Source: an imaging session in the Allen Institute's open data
# VIP interneurons that stayed quiet until the mouse stopped working

VIP interneurons are often described as the cells through which arousal and reward reach the cortex. In this mouse they were least active when that description predicts the most. For sixteen minutes the animal watched pictures, licked when they changed and drank its rewards, while the VIP cells of three visual areas stayed almost silent. Then it gave up. The same pictures kept flashing, and the cells became on average about four times as active. Their well-known response to a missing picture grew by the same factor.

There were two further surprises. Three quarters of the cells favoured the same one of eight familiar pictures. And on a blank screen, small body movements could briefly push the cells of primary visual cortex and those of the higher areas in opposite directions.

## The circuit and the experiment

VIP cells, named for the vasoactive intestinal peptide they make, are inhibitory neurons concentrated in the upper cortical layers. Other work has shown that they mainly inhibit somatostatin (SST) interneurons, which inhibit pyramidal cells and also inhibit the VIP cells in return. Active VIP cells can therefore release pyramidal cells from inhibition. In visual cortex they are excited during running and prefer weak stimuli, whereas SST cells prefer strong ones (Millman and colleagues, eLife, 2020). Only VIP cells were recorded here, so everything said below about their partners is inference.

Two-photon imaging of the calcium indicator GCaMP6f followed 79 VIP cells at once in an adult female mouse, about eleven times a second. Of these, 41 lay in primary visual cortex (V1, 151 and 189 µm deep), 17 in the lateromedial area (LM, 225 µm) and 21 in the anterolateral area (AL, 151 and 221 µm). A few of those in LM may be processes or stray signal from another depth. Activity is given as the percentage rise in fluorescence above rest (ΔF/F), or as the rate of detectable calcium events, which misses many spikes. Error ranges and shading are standard errors unless stated otherwise.

For an hour, a natural picture flashed for 0.25 s every 0.75 s, and the mouse earned water by licking when it changed to a different one. Five minutes of grey screen came before and after, and a short film, shown ten times, closed the session. The mouse knew the eight pictures from 37 earlier sessions. One thing was new: for the first time in its training, occasional flashes were left out.

This mouse was not a runner. It ran forward faster than 5 cm/s for only 0.3% of the session and otherwise sat or fidgeted, so locomotion, usually a dominant influence on VIP cells, was nearly absent. It caught 41 of 77 changes in the first 16.4 minutes, and 2 of 259 thereafter. I call these periods "working" and "after quitting".

## 1. The cells were quietest while the mouse worked

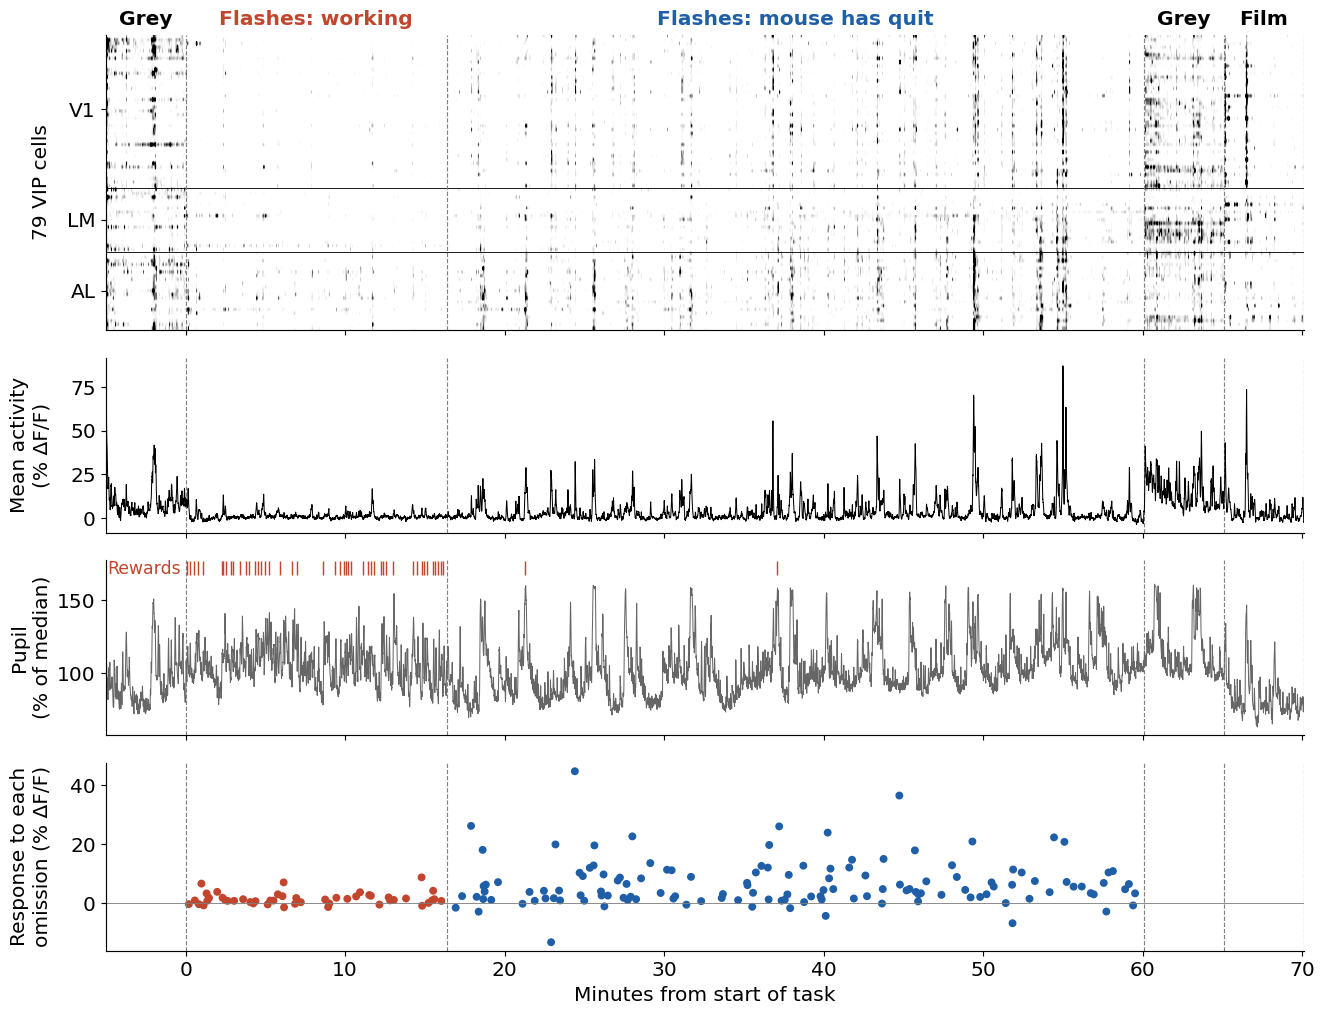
The top panel shows each cell as a row, darker when active. On the opening grey screen, once an initial burst had passed, the average cell produced 4.5 events per minute. During work this fell to 0.56 (0.20 in V1, 0.66 in LM and 1.2 in AL). After quitting it rose to 2.1, with 76 of the 79 cells increasing. Mean fluorescence followed the same course, from about 8% to 1% to 4%.

The recovery began promptly, from 0.42 events per minute in the last five minutes of work to 1.48 in the next five. The rate then climbed unevenly to about 4 near minute 53, and fell back to 1.1 in the last four minutes of flashes. Much of this activity came in bursts: half of the events fell in the fifth of the time when the pupil was widest.

The quiet period was not a drowsy one. The pupil was slightly wider during work (105% of its session median, against 99% afterwards), and the wheel moved more often (20% of the time, against 6%). Nor did the act of moving account for the silence. In moments at least five seconds clear of licking and wheel movement, which were scarce during work, the rates were 0.17 during work and 1.18 afterwards. The eye also rested in a different position after quitting, shifting the pictures on the retina, but with gaze and pupil both matched the rate still tripled.

A more serious rival is focus. The tissue drifted slowly throughout the session, and the resting brightness of most cells changed more than twofold against their surroundings. But activity rose both in the 43 cells that were fading (0.63 to 1.72 events per minute) and in the 36 that were brightening (0.48 to 2.64). Drift may inflate the late climb, but it does not explain the recovery.

My guess is that, in this animal, attending to familiar pictures strengthened the inhibition that VIP cells receive, perhaps from SST cells. The mouse quit only once, however, so engagement cannot be separated from thirst, the end of drinking or elapsed time.

## 2. The response to a missing picture was four times larger after quitting

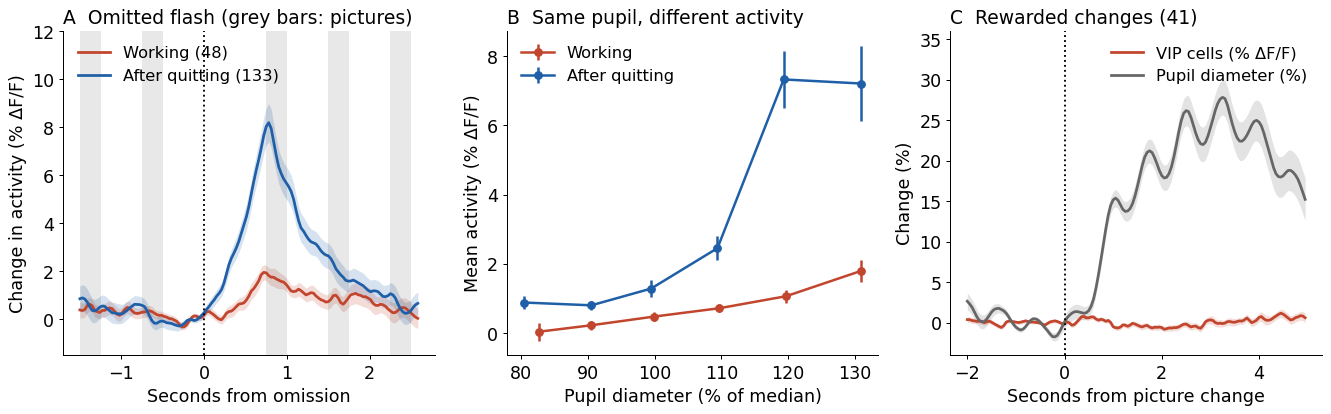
With familiar pictures, VIP cells are known to be suppressed by each flash, to ramp up between flashes, and to keep ramping when a flash is omitted (Garrett and colleagues, eLife, 2020). These cells did the same (left panel). Their fluorescence peaked 0.8 s after the missing picture was due, just after the next one arrived to cut the ramp off.

The size of the ramp depended on the period. The first 48 omissions this mouse had ever met, all during work, raised activity by only 1.6 ± 0.3%, and 10 cells responded reliably. The 133 omissions after quitting raised it by 6.7 ± 0.7%, and 74 cells responded, or about 65 when the number of omissions was matched. LM responded most (9.5%), followed by AL (6.3%) and V1 (5.8%). Single omissions remained erratic: about a quarter produced less than 2% and another quarter more than 10%.

A signal of surprise might be expected to be largest at first and then fade. A slowly learned signal should grow steadily. Here the first 24 omissions gave 1.5%, the next 24 gave 1.6%, and the following 24 gave 6.3%, after which the response held level. The best estimate of the transition, made from the cells alone, was minute 17.3, about a minute after the mouse quit (95% interval, minutes 15.5 to 22.6). The scatter is large enough that a steady rise fits only a little worse than a step, so learning is not excluded.

The difference survived matching for pupil size (1.4% against 5.4%) and for stillness (1.8% against 6.7%). It also held for omissions at least three seconds from any lick (1.3% against 6.8%), although only 11 of these fell during work and stricter limits leave too few to judge.

Because the ramp grew by about the same factor as ongoing activity, one general change in excitability could explain both. A study averaging the whole hour would have drawn nearly all of its omission response from a mouse that was no longer doing the task.

## 3. During work, reward and arousal barely moved the cells

After quitting, the cells behaved like ordinary arousal-sensitive VIP cells: 69 of 79 were reliably more active when the pupil was wider. Each 10% of extra pupil diameter came with 1.7% more fluorescence. During work 28 cells still followed the pupil, but the same widening brought only 0.3% (middle panel, which leaves out the favoured picture described next). With the pupil 15 to 35% above its median, activity averaged 7.3% after quitting and 1.2% during work.

Rewards make the point most plainly (right panel). The 41 correctly reported changes during work widened the pupil by 24% within about three seconds, yet VIP activity changed by −0.1 ± 0.2% over the first two seconds and stayed flat over the next two. Five cells did brighten, all in the upper V1 plane, but I do not count them as secure reward responses. The background of that plane brightened too, and cells drifting into focus tended to brighten while those drifting out dimmed, as expected if licking shifted the tissue slightly.

This contrasts with an auditory task in which reward recruited 83% of task-responsive VIP cells across the dorsal cortex during initial learning (Szadai and colleagues, eLife, 2022). Rewards here were long familiar and arrived amid flashing pictures, and either difference could matter. Only two were earned after quitting, too few to tell whether the cells would have responded then. One possibility is that the arousal input still arrived during work but could not lift strongly inhibited cells to threshold. Whatever the cause, pupil size alone was a poor guide to the state of this circuit.

## 4. Most cells favoured the same picture

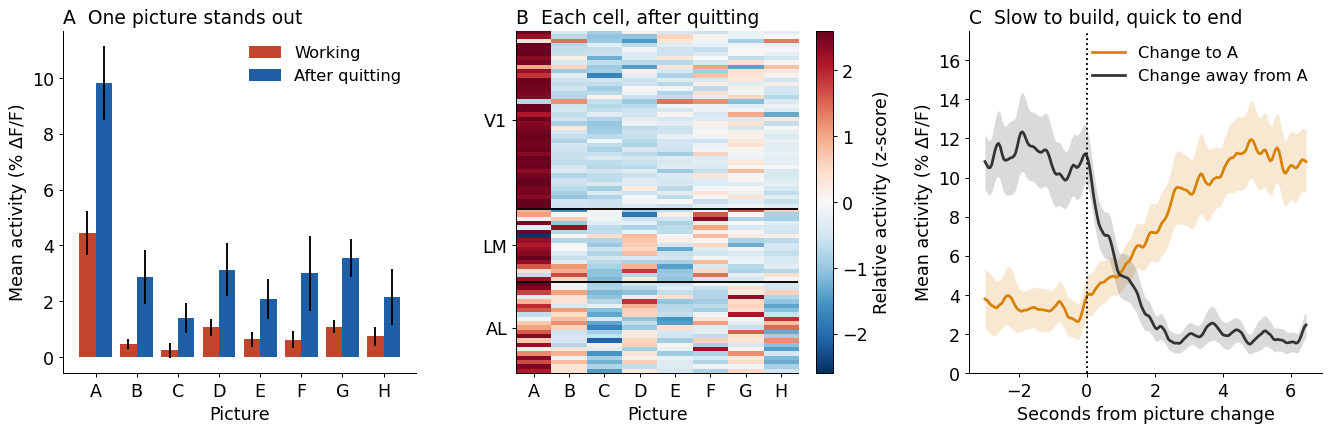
One picture, here called A, stood apart from the other seven. After quitting, activity averaged 9.8% while A was being repeated and 2.6% during the others. A gave the highest fluorescence in 61 of the 79 cells: 38 of 41 in V1, 10 of 17 in LM and 13 of 21 in AL. Judged by the sparser detected events, it was best for about half. The working period provides an independent test. There A again won, by 4.4% to 0.7%, and gave the highest fluorescence in 60 cells. In neither period did any of 5,000 shuffles of the picture labels produce so strong a winner.

A did not simply excite the mouse. After quitting, the pupil was slightly smaller and the wheel quieter during A. When the mouse sat still with a small or middling pupil, the contrast was even sharper, 7.2% against 0.9%. The surrounding tissue showed only a tenth of the effect seen in the cells. The mouse caught 6 of 9 changes to A, unremarkable beside its overall rate.

The timing suggests that A permitted activity more than it drove it. Even with A, events were rarest 0.1 to 0.2 s after the picture appeared. They came mostly in the grey gaps. All three areas showed a peak just after the picture vanished, at about 0.3 s, and LM and AL a slightly larger one around the time the next flash was due. The first peak, sharpest in V1, could also reflect excitation evoked by A's disappearance.

VIP cells thus shared a largely common signal about which picture was present, with little division of labour among them. A plausible reason is that they all feel the same pooled inhibition, and that A recruits it least. A might, for example, have little contrast in the part of the visual field that these cells serve. The pictures themselves were not available, so this is untested.

## 5. Activity under that picture built up over several flashes

After a change to A, activity took 1.9 s to get halfway to its new level (95% interval, 1.2 to 2.7 s) and nearly four seconds, or five flashes, to approach it. After a change away from A it fell halfway in 0.7 s (0.5 to 1.0 s), within a single flash cycle (right panel above; 33 changes each way).

Accumulating calcium and the nonlinearity of the indicator could produce some of this asymmetry. But the rate of new events also rose, from 2.4 per minute on the first two flashes of A to 4.1 on the fifth to ninth. Repeating the other pictures produced no such growth (1.4 to 1.3).

In V1, VIP cells are known to grow more responsive over seconds of sustained stimulation while most SST cells adapt (Heintz and colleagues, Nature Communications, 2022). The same process could operate here. Inhibition evoked by A would wane with repetition until the VIP cells escaped, and a different picture would restore it at once through unadapted inputs.

## 6. When the flashes ended, the ramp became a sustained state

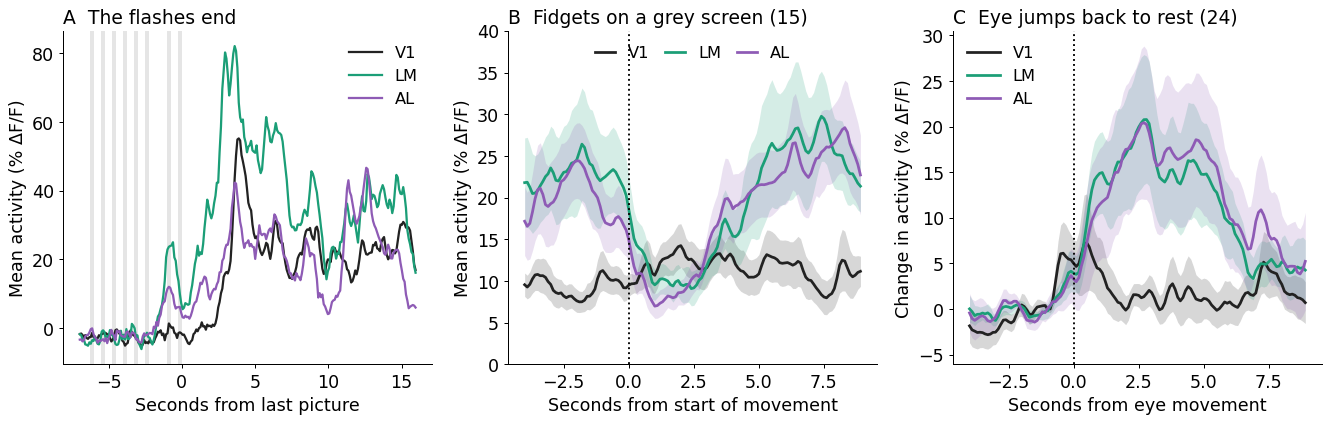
The end of the task amounted to an omission that never finished (left panel; the small bump just before it follows a real omission). Activity had averaged 1.8% over the last minute of flashes. It climbed to a peak of 55% at 3.8 s after the final picture, with LM rising first and V1 last. The wheel was still, and the pupil widened by only 7%. This happened once, so the exact timing is an anecdote.

The persistence is better established. Activity averaged 23% in the first minute of grey and was still 11% in the fifth. Across the five minutes the cells produced 6.7 events per minute, their highest rate in any block. With the mouse still and the pupil matched, grey gave 12.2% against 2.7% during flashes.

The cells most active on this closing grey were those that responded most to omissions (rank correlation 0.67) and those most raised by picture A (0.77). Allowing for each cell's brightness and signal size, these links remained at 0.49 and 0.60. The link with activity during the film did not (0.34, falling to −0.16). During the film mean activity fell to 3.7%, although 28 cells followed it repeatably, including 12 of 21 in AL and only 8 of 41 in V1.

The economical reading is that omissions, picture A and the blank screen all uncover one tendency: these cells become active when visual suppression lifts. They were also active on the opening grey screen, before any flash that day. The omission ramp may then be just the first moments of a slow release, needing no prediction of the missing picture. Electrical recordings in this task likewise found visual cortical firing ramping straight through the time of the omitted picture (Nitzan and Buzsáki, Science Advances, 2025). An additional contribution from expectation is not ruled out.

Partly different cells led the activity in the opening and closing grey periods. That turnover tracked each cell's change in focus (correlation 0.61), so it should not be read as plasticity.

## 7. V1 and the higher areas parted company when the mouse moved

Without any stimulus, VIP cells fluctuated in regional groups. On the closing grey screen, the mean activity at the two V1 depths correlated at 0.84 and at the two AL depths at 0.79. LM and AL correlated at 0.68, but V1 correlated with them at only 0.41 and 0.33. Discounting pupil, movement and eye position left the two V1 depths at 0.81 and reduced V1 with AL to 0.11. Most of the coordination within an area was therefore something other than measured arousal.

Fidgets exposed the division (middle panel). Early in 15 bouts of wheel movement on grey, typically about four seconds long, the pupil widened by 23% and V1 activity rose from 9% to 13%. Activity in LM and AL fell from 22% to 9%, and recovered after the movement ended. The fall appeared in 13 of the 15 bouts and in 32 of 38 cells. Cells drifting into focus and cells drifting out both showed it, which argues against a simple shift of the tissue.

The effect depended on context. On the opening grey, V1 rose from 6% to 11% while LM and AL fell from 11% to 6%. The steepest falls came from a handful of closely spaced bouts on the closing grey, which began from unusually high activity and left V1 unchanged. During flashes after quitting, fidgets raised V1 by 7.6 percentage points and also raised LM and AL by about 3. During work they did almost nothing.

Eye movements gave the complementary pattern (right panel). The eye tended to jump sideways during a fidget, then either drift or jump back. After 24 return jumps, made after quitting, LM and AL rose by 16 and 15 points, although the pupil, already wide, dilated no further overall. V1 showed a brief bump at the jump and then stood only 2 points higher, within chance. A few large bursts inflate these means, and the median rises were 8, 10 and 0. About two thirds of return jumps closely followed a wheel movement, but fidgets that ended without one left no such rise.

As a guess, movement brings both excitation and inhibition to VIP cells, with inhibition weighing more in LM and AL on a blank screen. The bursts after return jumps may be tied to the eye movement itself or to the shift of the retinal image, since nearly all occurred during flashes. Each area was sampled at a single site, so the differences could reflect position in the visual field as much as area identity.

## What this session suggests

In this mouse, VIP activity seemed to need an opening. Blank screens, missing flashes and one particular picture provided it, and arousal had much more effect once the animal had stopped working. If VIP cells disinhibit pyramidal cells here as they do elsewhere, that route was probably little used while the mouse detected changes among familiar pictures. This is one animal, with modest performance, hardly any running and a single change of state. The decisive test would be a mouse that quits and then resumes: if engagement is the cause, its VIP cells should fall silent again.

